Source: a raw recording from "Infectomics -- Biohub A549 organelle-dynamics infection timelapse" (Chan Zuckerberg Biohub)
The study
Live A549 human lung adenocarcinoma cells carrying fluorescent reporters were filmed on the Mantis label-free and light-sheet microscope in three conditions: uninfected, dengue virus (MOI 5) and Zika virus (MOI 5), with 81 fields each. The collection pairs label-free and fluorescence images of cells with and without virus over time.

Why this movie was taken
It is one field of the uninfected control well, B2, with no virus or vehicle added. Left panel: fluorescence, green = CAAX-mScarlet (plasma membrane), magenta = H2B-IFP (nucleus). Right panel: label-free phase of the same field, one plane. There are 11 frames, 120 min apart, from 5 h to 25 h after the other wells were infected (taking the archive's 'hours post perturbation' as the first frame). 0.260 µm per pixel. Fluorescence is a projection that may not span the cells' whole depth, shown with gamma 0.7 and fixed contrast; the brightest parts can saturate. Bleaching, drift and focus are not corrected. No channel reports infection. Fields of one well can overlap, so they are not independent replicates. The field was not chosen for what it shows and may be uneventful.

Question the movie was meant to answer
How do the membrane, nuclei, shape, number and arrangement of uninfected A549 cells look over these 20 h, as a baseline for the infected wells?

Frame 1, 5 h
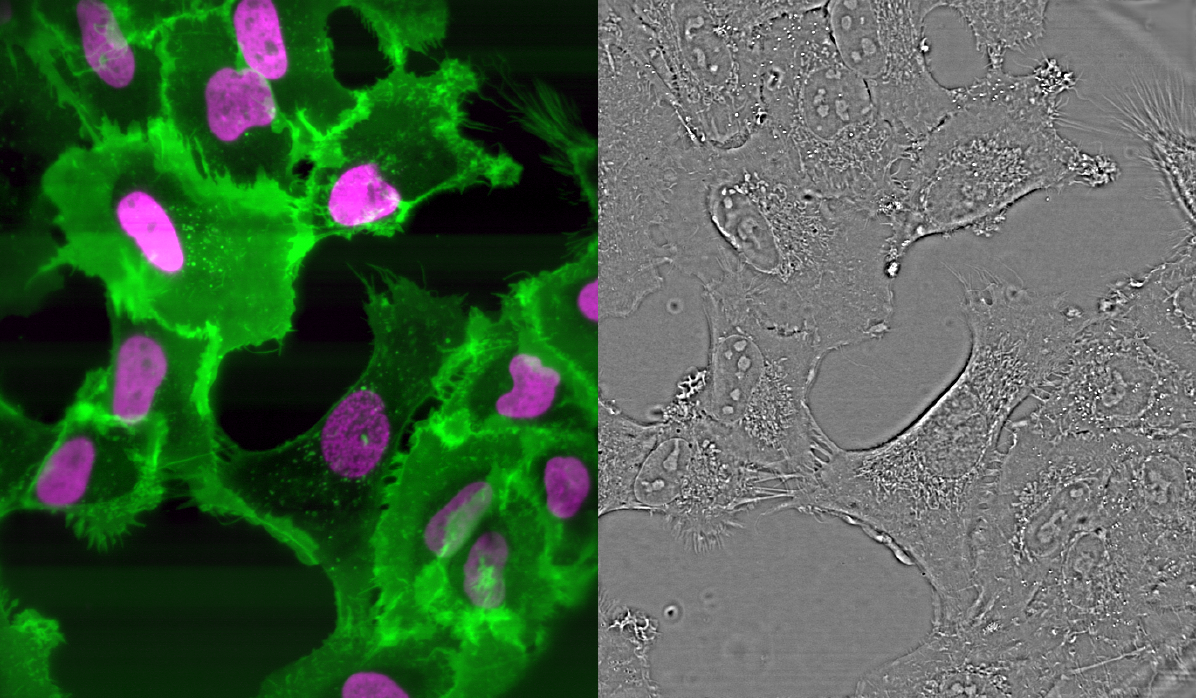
These are A549 cells, an epithelial line from a human lung adenocarcinoma, growing as a flat, incomplete sheet. Each cell adheres to the substrate, pushes out actin-driven protrusions, pulls on its neighbours and divides, in A549 cultures typically about once a day. CAAX-mScarlet is anchored by its lipid tail to the inner face of the plasma membrane, and H2B-IFP is built into chromatin, so together they report cell outline, nuclear shape and mitosis. With no virus added, the 20 h ahead show how much spreading, movement, division or death occurs without infection.

At 5 h the cells look healthy and subconfluent. About fourteen nuclei are wholly or partly in view, most smooth and oval, a few indented, and phase shows nucleoli in many of them. No cell is rounded up or has a metaphase plate. The central cell's chromatin is unusually mottled, with nucleoli hard to see, possibly early condensation before mitosis.

CAAX signal is strongest where neighbours meet, probably because membranes overlap and fold there. Fine filopodia or retraction fibres fringe the free edges, while smooth concave edges around the gaps suggest contractile tension between adhesions. CAAX puncta near nuclei are probably endosomal membrane. Differing H2B brightness probably reflects reporter expression more than DNA content.

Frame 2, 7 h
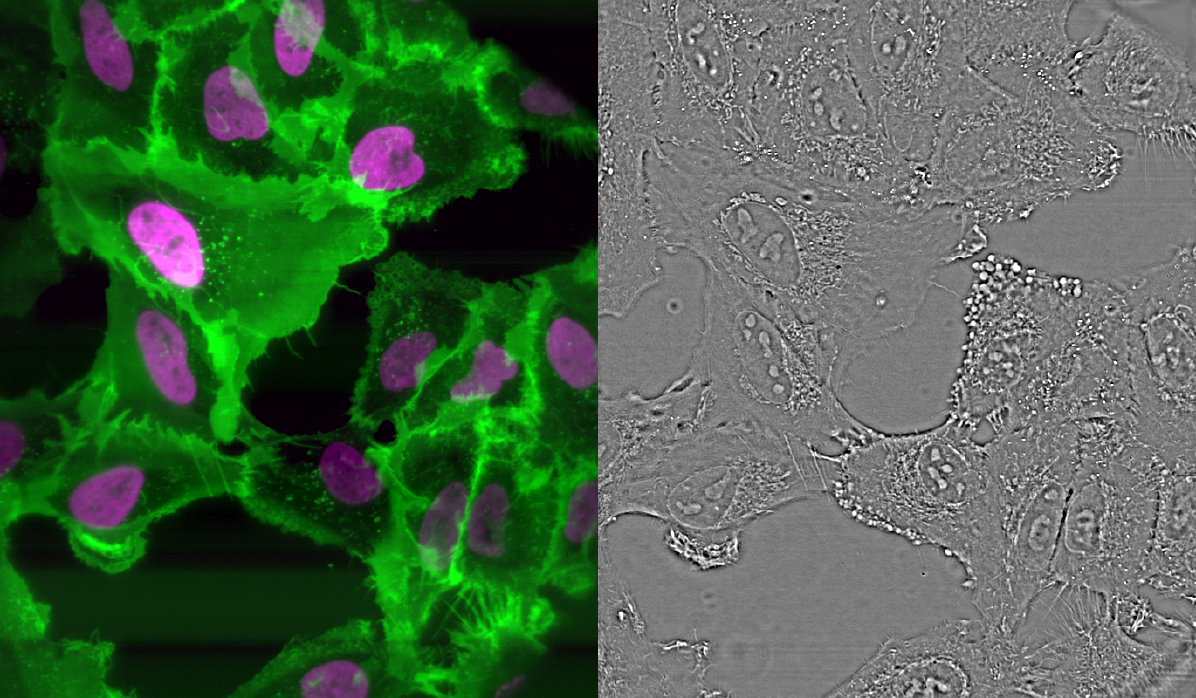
The central cell has divided, which supports the earlier reading of its mottled chromatin as prophase. Its single large nucleus is replaced by two smaller ones with nearly equal total H2B, as expected of sisters, and with smooth interphase chromatin and visible nucleoli. Condensation, segregation and nuclear reassembly therefore all fell between frames. The daughters are already flat, but their free edges are studded with small blebs, seen as CAAX rings and as beads in phase. In other cells such blebbing is common after mitosis, when cortical pressure pushes membrane off actin before adhesions and lamellipodia are rebuilt. Here it is probably respreading rather than death, since both nuclei look intact.

Nearby, the cell with the brightest nucleus has pushed a broad lamella into the central gap. Its nucleus covers more area, from about 250 to over 300 µm², consistent with flattening as the cell spreads; its lower H2B signal adds nothing, because most nuclei in the field dimmed over the same interval. Neighbours have closed the small upper gap, and a lower-left cell has raised a curled ruffle at its free edge, probably actin-driven.

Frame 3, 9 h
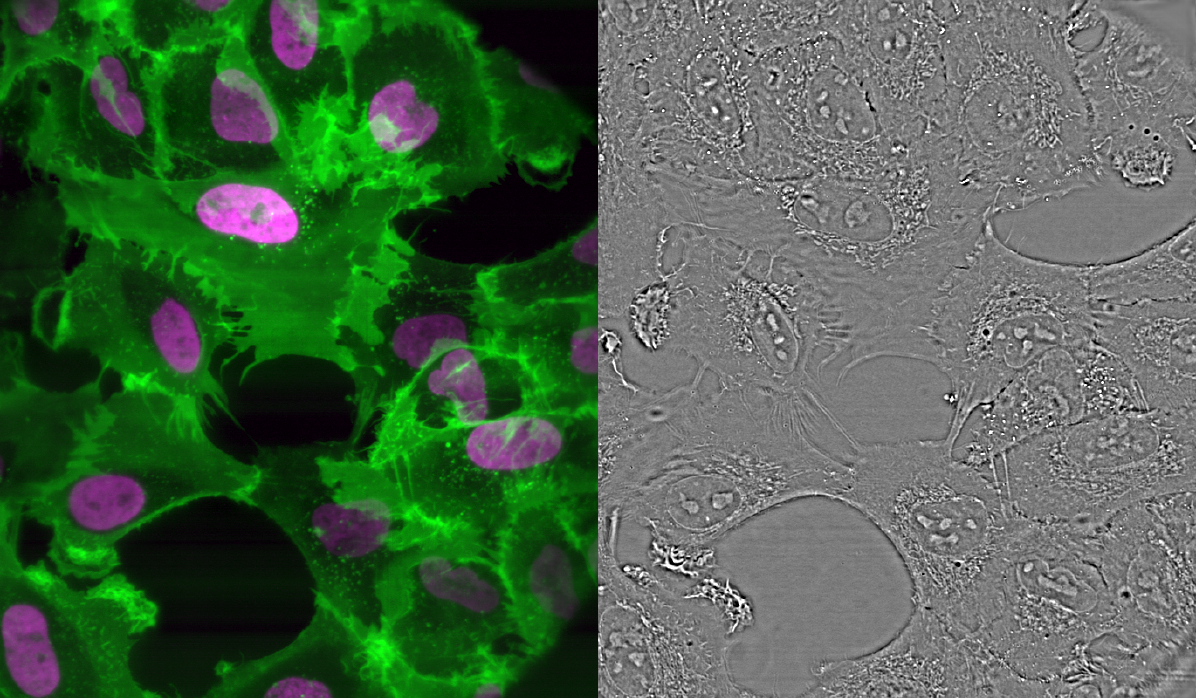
The brightest-nucleus cell has advanced across the central gap and met the cells on the far side, splitting the open space in two. Its nucleus has moved about 22 µm, nearly one nuclear length, toward the gap and rotated, with the CAAX puncta, probably endosomes, still ahead of it. This fits front-led migration, in which Rac- and Arp2/3-driven actin extends the lamella and actomyosin pulls the nucleus after it. Ragged CAAX-rich patches at the new border suggest overlapping, ruffling membranes; stable junctions cannot be inferred. The nucleus keeps the larger area it reached at 7 h, about 325 µm², as expected if the cell stays well spread.

The likely daughters have lost their bleb fringe and kept intact nuclei, supporting postmitotic respreading over death. Fibres beside the shrunken gap probably mark adhesions left by withdrawing edges, while the lower gap's smooth arc suggests contractile tension. Curled ruffles persist at lower left and appear on other free edges. No cell is visibly in mitosis.

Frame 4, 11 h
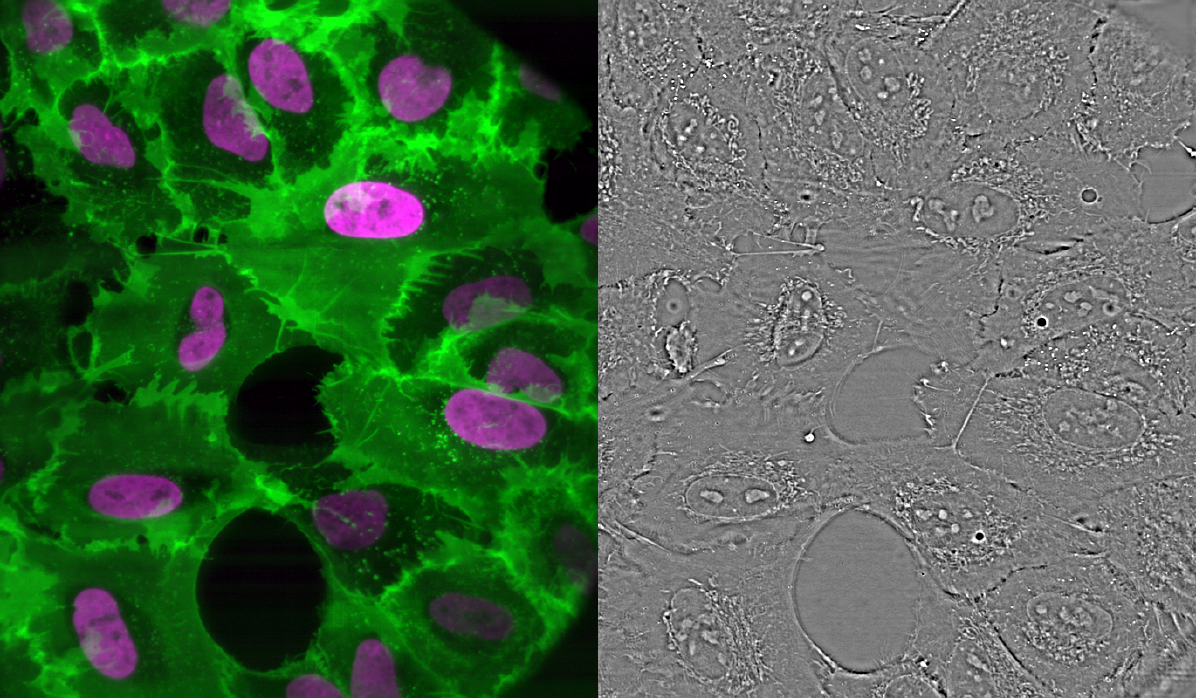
The sheet is closing its gaps by crawling, with no mitotic or dying cell visible. The brightest-nucleus cell has carried on across the field: its nucleus moved more than one nuclear length, largely filling the upper-right gap, while taut CAAX strands with small holes mark its trailing side. This suggests that front protrusion is coupled to rear contraction, with some rear adhesions releasing slowly.

A cell on the far side has pushed a spiky lamella into the central gap, its nucleus and perinuclear puncta following. The lower-left cell's curled ruffles have given way to a flat lamella, and its nucleus has moved toward the narrowed lower gap. Those ruffles were probably protrusions that had not yet adhered. The opposite rims remain smooth, consistent with contractile tension there.

The cell left of the central gap now has a pinched, two-lobed nucleus. With no rounding or new cell border visible, deformation or folding seems likelier than division, though two closely apposed nuclei remain possible.

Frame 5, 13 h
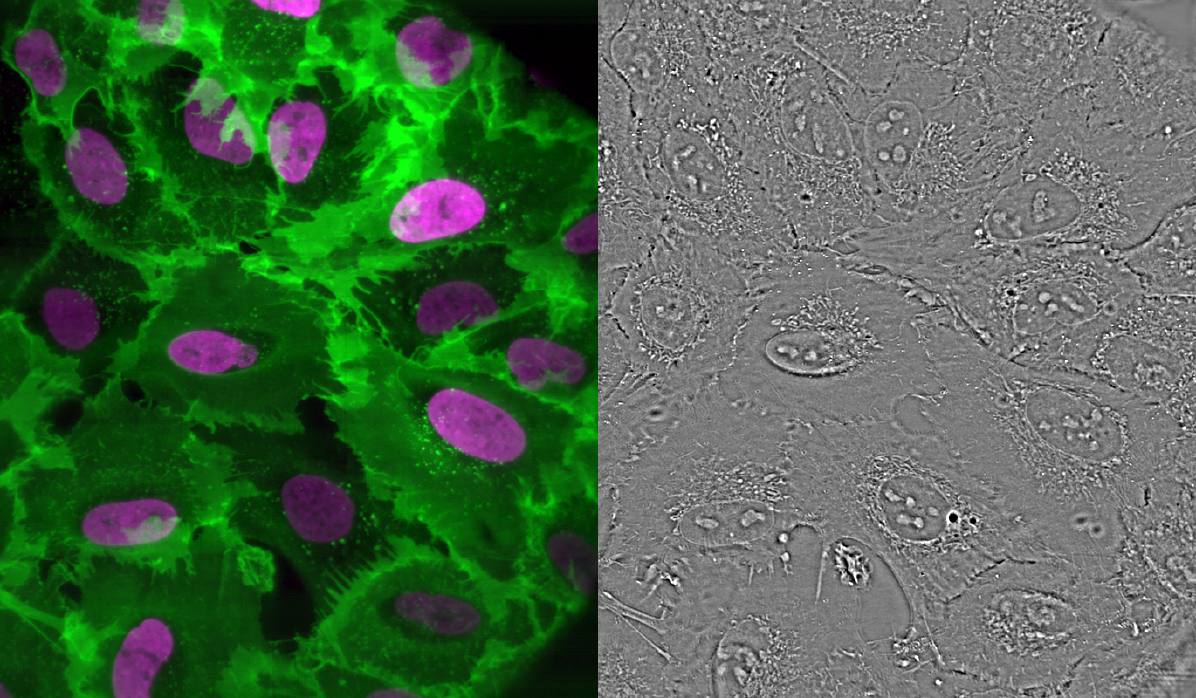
The cells keep closing the sheet by crawling, again without a visible mitotic figure. The pinched-nucleus cell and the far-side cell opposite it have nearly sealed the central gap and now meet along a ragged, CAAX-rich border. The brightest-nucleus cell has moved on by more than half a nuclear length, puncta still leading, and the gap beyond it has closed. Behind it lie broad, frayed CAAX sheets, probably trailing lamella overlapping neighbours, where 11 h showed taut strands; the pinched-nucleus cell has widened into the vacated space.

That cell's nucleus is now one oval, lying crosswise with a small, fainter bud at one end. This favours deformation over division or two apposed nuclei; the bud could be a residual lobe or nuclear bleb.

The lower gap has shrunk as bordering cells spread into it. A meshy CAAX-positive body without visible H2B, granular in phase, sits at its rim, perhaps a curled ruffle or cell fragment. A dim-nucleus cell has appeared at the left, probably by migration.

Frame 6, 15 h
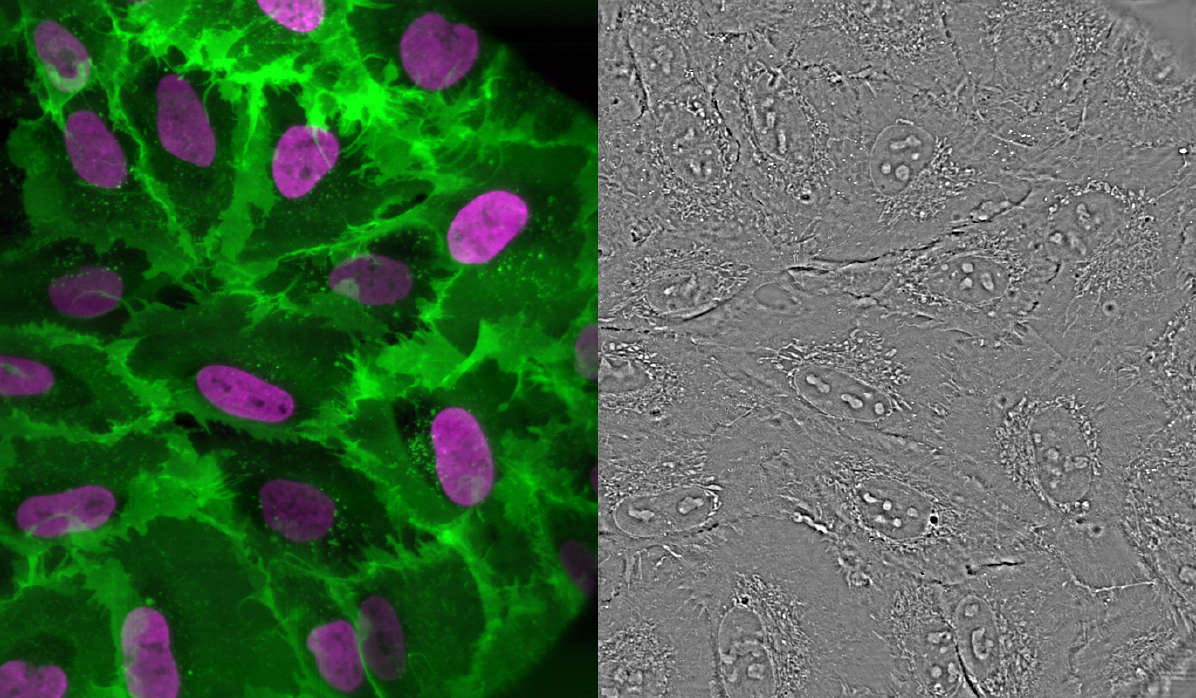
The sheet is now almost continuous, and cells keep trading places by crawling within it. The dim-nucleus cell below the brightest one, which can be followed back as one of the two daughters of the early division, has slid about 23 µm, one nuclear length, toward the centre, into territory the brightest cell vacated. Its likely sister, with matching dim H2B, stays beside the former lower gap, so the pair has separated widely. The frayed CAAX sheets have given way to a narrow, straight border, dark in phase, probably a junction or overlap pulled taut.

The central and lower gaps are essentially closed by flat lamellae, with only small holes remaining. The meshy body at the lower rim is no longer distinguishable, so it may have flattened, been covered or drifted away.

The formerly pinched nucleus is now a smooth, elongated oval without its bud and has intact nucleoli. This supports reversible deformation, although rotation could hide a small lobe. Two nuclei lie side by side near the bottom, but their unequal H2B signal and separate positions at 13 h point to neighbours converging, not a division. No mitotic or dying cell is visible.

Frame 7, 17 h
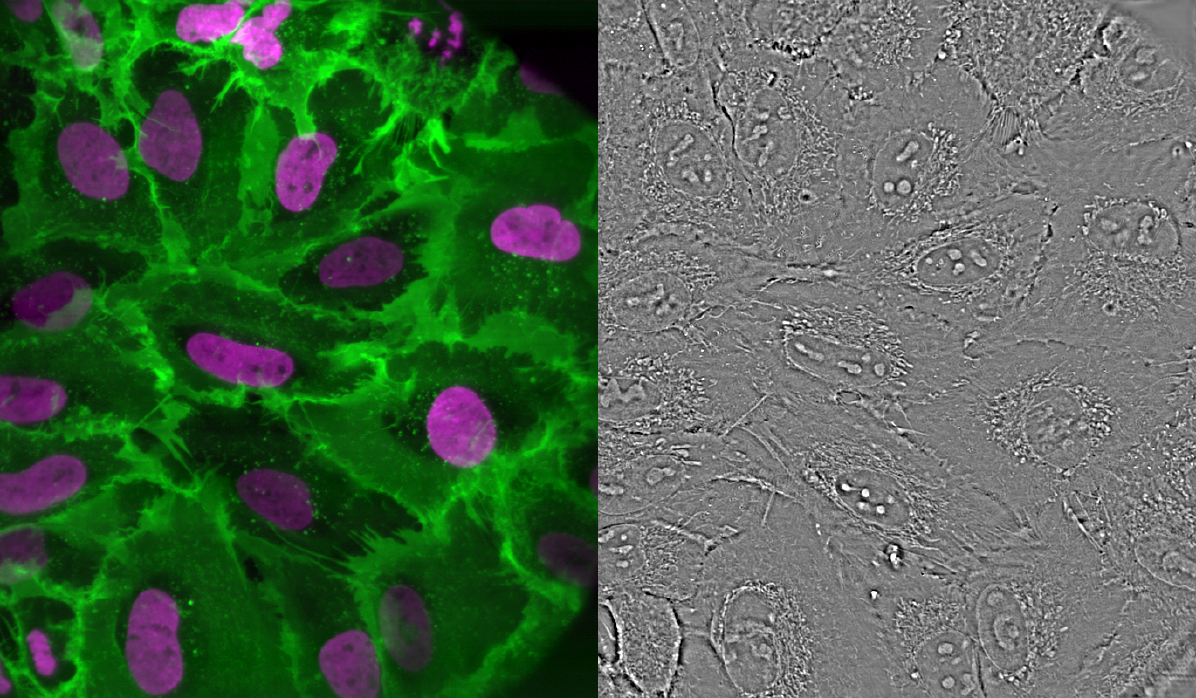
Cells in the crowded sheet are entering and leaving mitosis, with the first overt mitotic figures of the movie. At the lower-left edge, a cell has rounded up, with a thick refractile rim in phase, and its H2B is packed into a short bar, most likely a metaphase plate seen edge-on. Near the top right, a nucleus that was intact at 15 h has become a cluster of bright clumps inside a contracted, granular cell tethered by retraction fibres. Prometaphase fits, since mitotic cells shrink their adhesions and stiffen their cortex, but the clumps are separate enough that apoptotic fragmentation remains possible.

At the top, where one bright nucleus lay partly in view at 15 h, two lobed nuclei of similar H2B brightness now lie side by side, one drawn to a point that touches the other. Their chromatin is decondensed, but bead-like blebs in phase border one cell, so they are probably sisters just out of mitosis.

The brightest-nucleus cell keeps crawling outward, but its nucleus has turned and become notched and creased, probably deformed by cytoskeletal forces. The two lower nuclei have drifted apart slightly, supporting passing neighbours over sisters.

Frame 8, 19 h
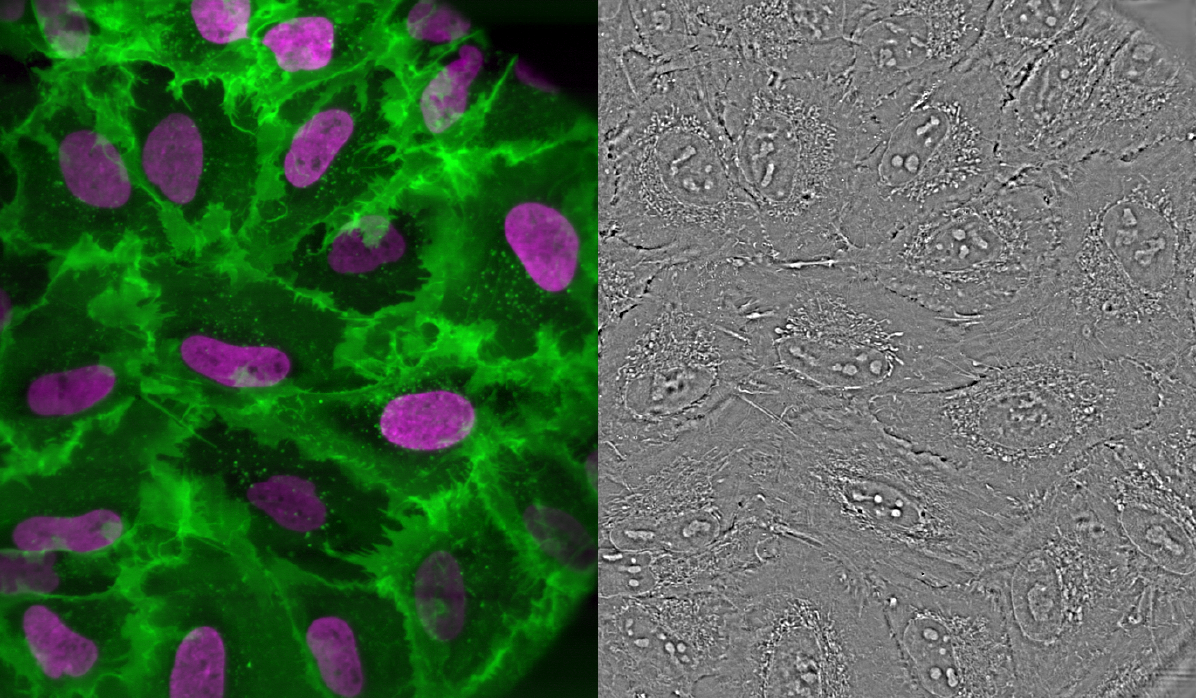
The mitotic cells have left mitosis and respread within two hours. Near the top right, the chromatin clumps have given way to intact nuclei in flat cells, one elongated with a bulge. No apoptotic debris remains, which favours prometaphase over fragmentation, although which two nuclei are sisters is uncertain. At the lower left, the metaphase bar and rounded cell are replaced by a flattened cell with an irregular, decondensed nucleus and re-formed nucleoli; its sister is not identifiable and may lie outside the field.

The two lobed nuclei at the top have rounded and moved apart, and a fine H2B thread about 4 µm long now joins them. This identifies them as sisters linked by a chromatin bridge, DNA that failed to separate at anaphase; in other human cells such bridges usually survive mitosis and last many hours into interphase (PMC7347108).

In the sheet, cells still shift and overlap. The brightest nucleus has turned and lost its notch, supporting reversible deformation, and the far-side cell's nucleus has also rotated. A CAAX-rich flap, probably a neighbour's lamella, now covers part of the dim, newly indented nucleus between them. The two lower nuclei have separated further.

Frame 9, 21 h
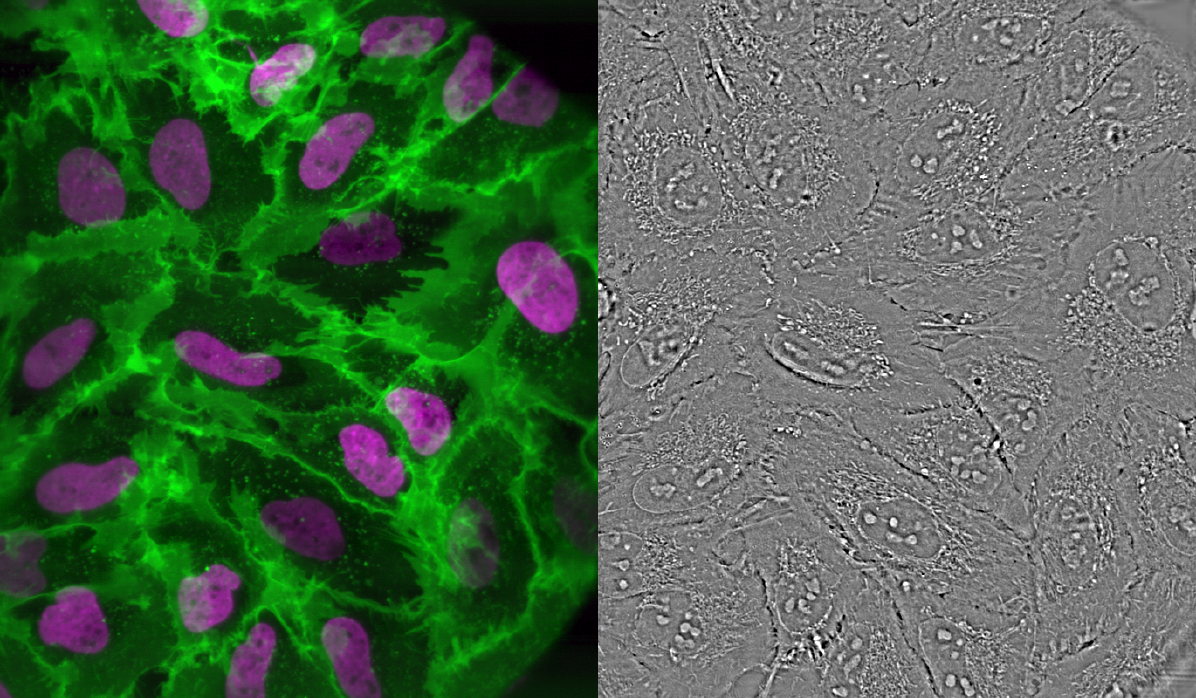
The crowded sheet keeps proliferating. The far-side cell, whose lamella helped fill the central gap, has completed mitosis and respread within this interval: its large nucleus, grainy and with indistinct nucleoli at 19 h and so possibly already in early prophase, has been replaced by two smaller nuclei of nearly identical H2B brightness and area. Their chromatin is decondensed, nucleoli have re-formed, and a sharp phase-dark border runs between them, supporting completed cytokinesis rather than a binucleate cell. No bleb fringe is visible, so respreading is probably well advanced.

Near the bottom edge, one oval nucleus has given way to two, one of them irregular with a small bud. A second division is plausible, but entry of a neighbour would look similar.

At the top, the bridged sisters have moved further apart. One nucleus trails a tapering H2B tail about 9 µm long toward the other, with only a faint speck between, so the bridge has been stretched until its middle has thinned below detection or broken.

Around the dim nucleus, the CAAX-rich neighbour has drawn back, leaving a serrated edge and exposing more of the CAAX-poor cell. Phase shows no gap there, so an overlapping lamella probably retracted. No cell visibly died.

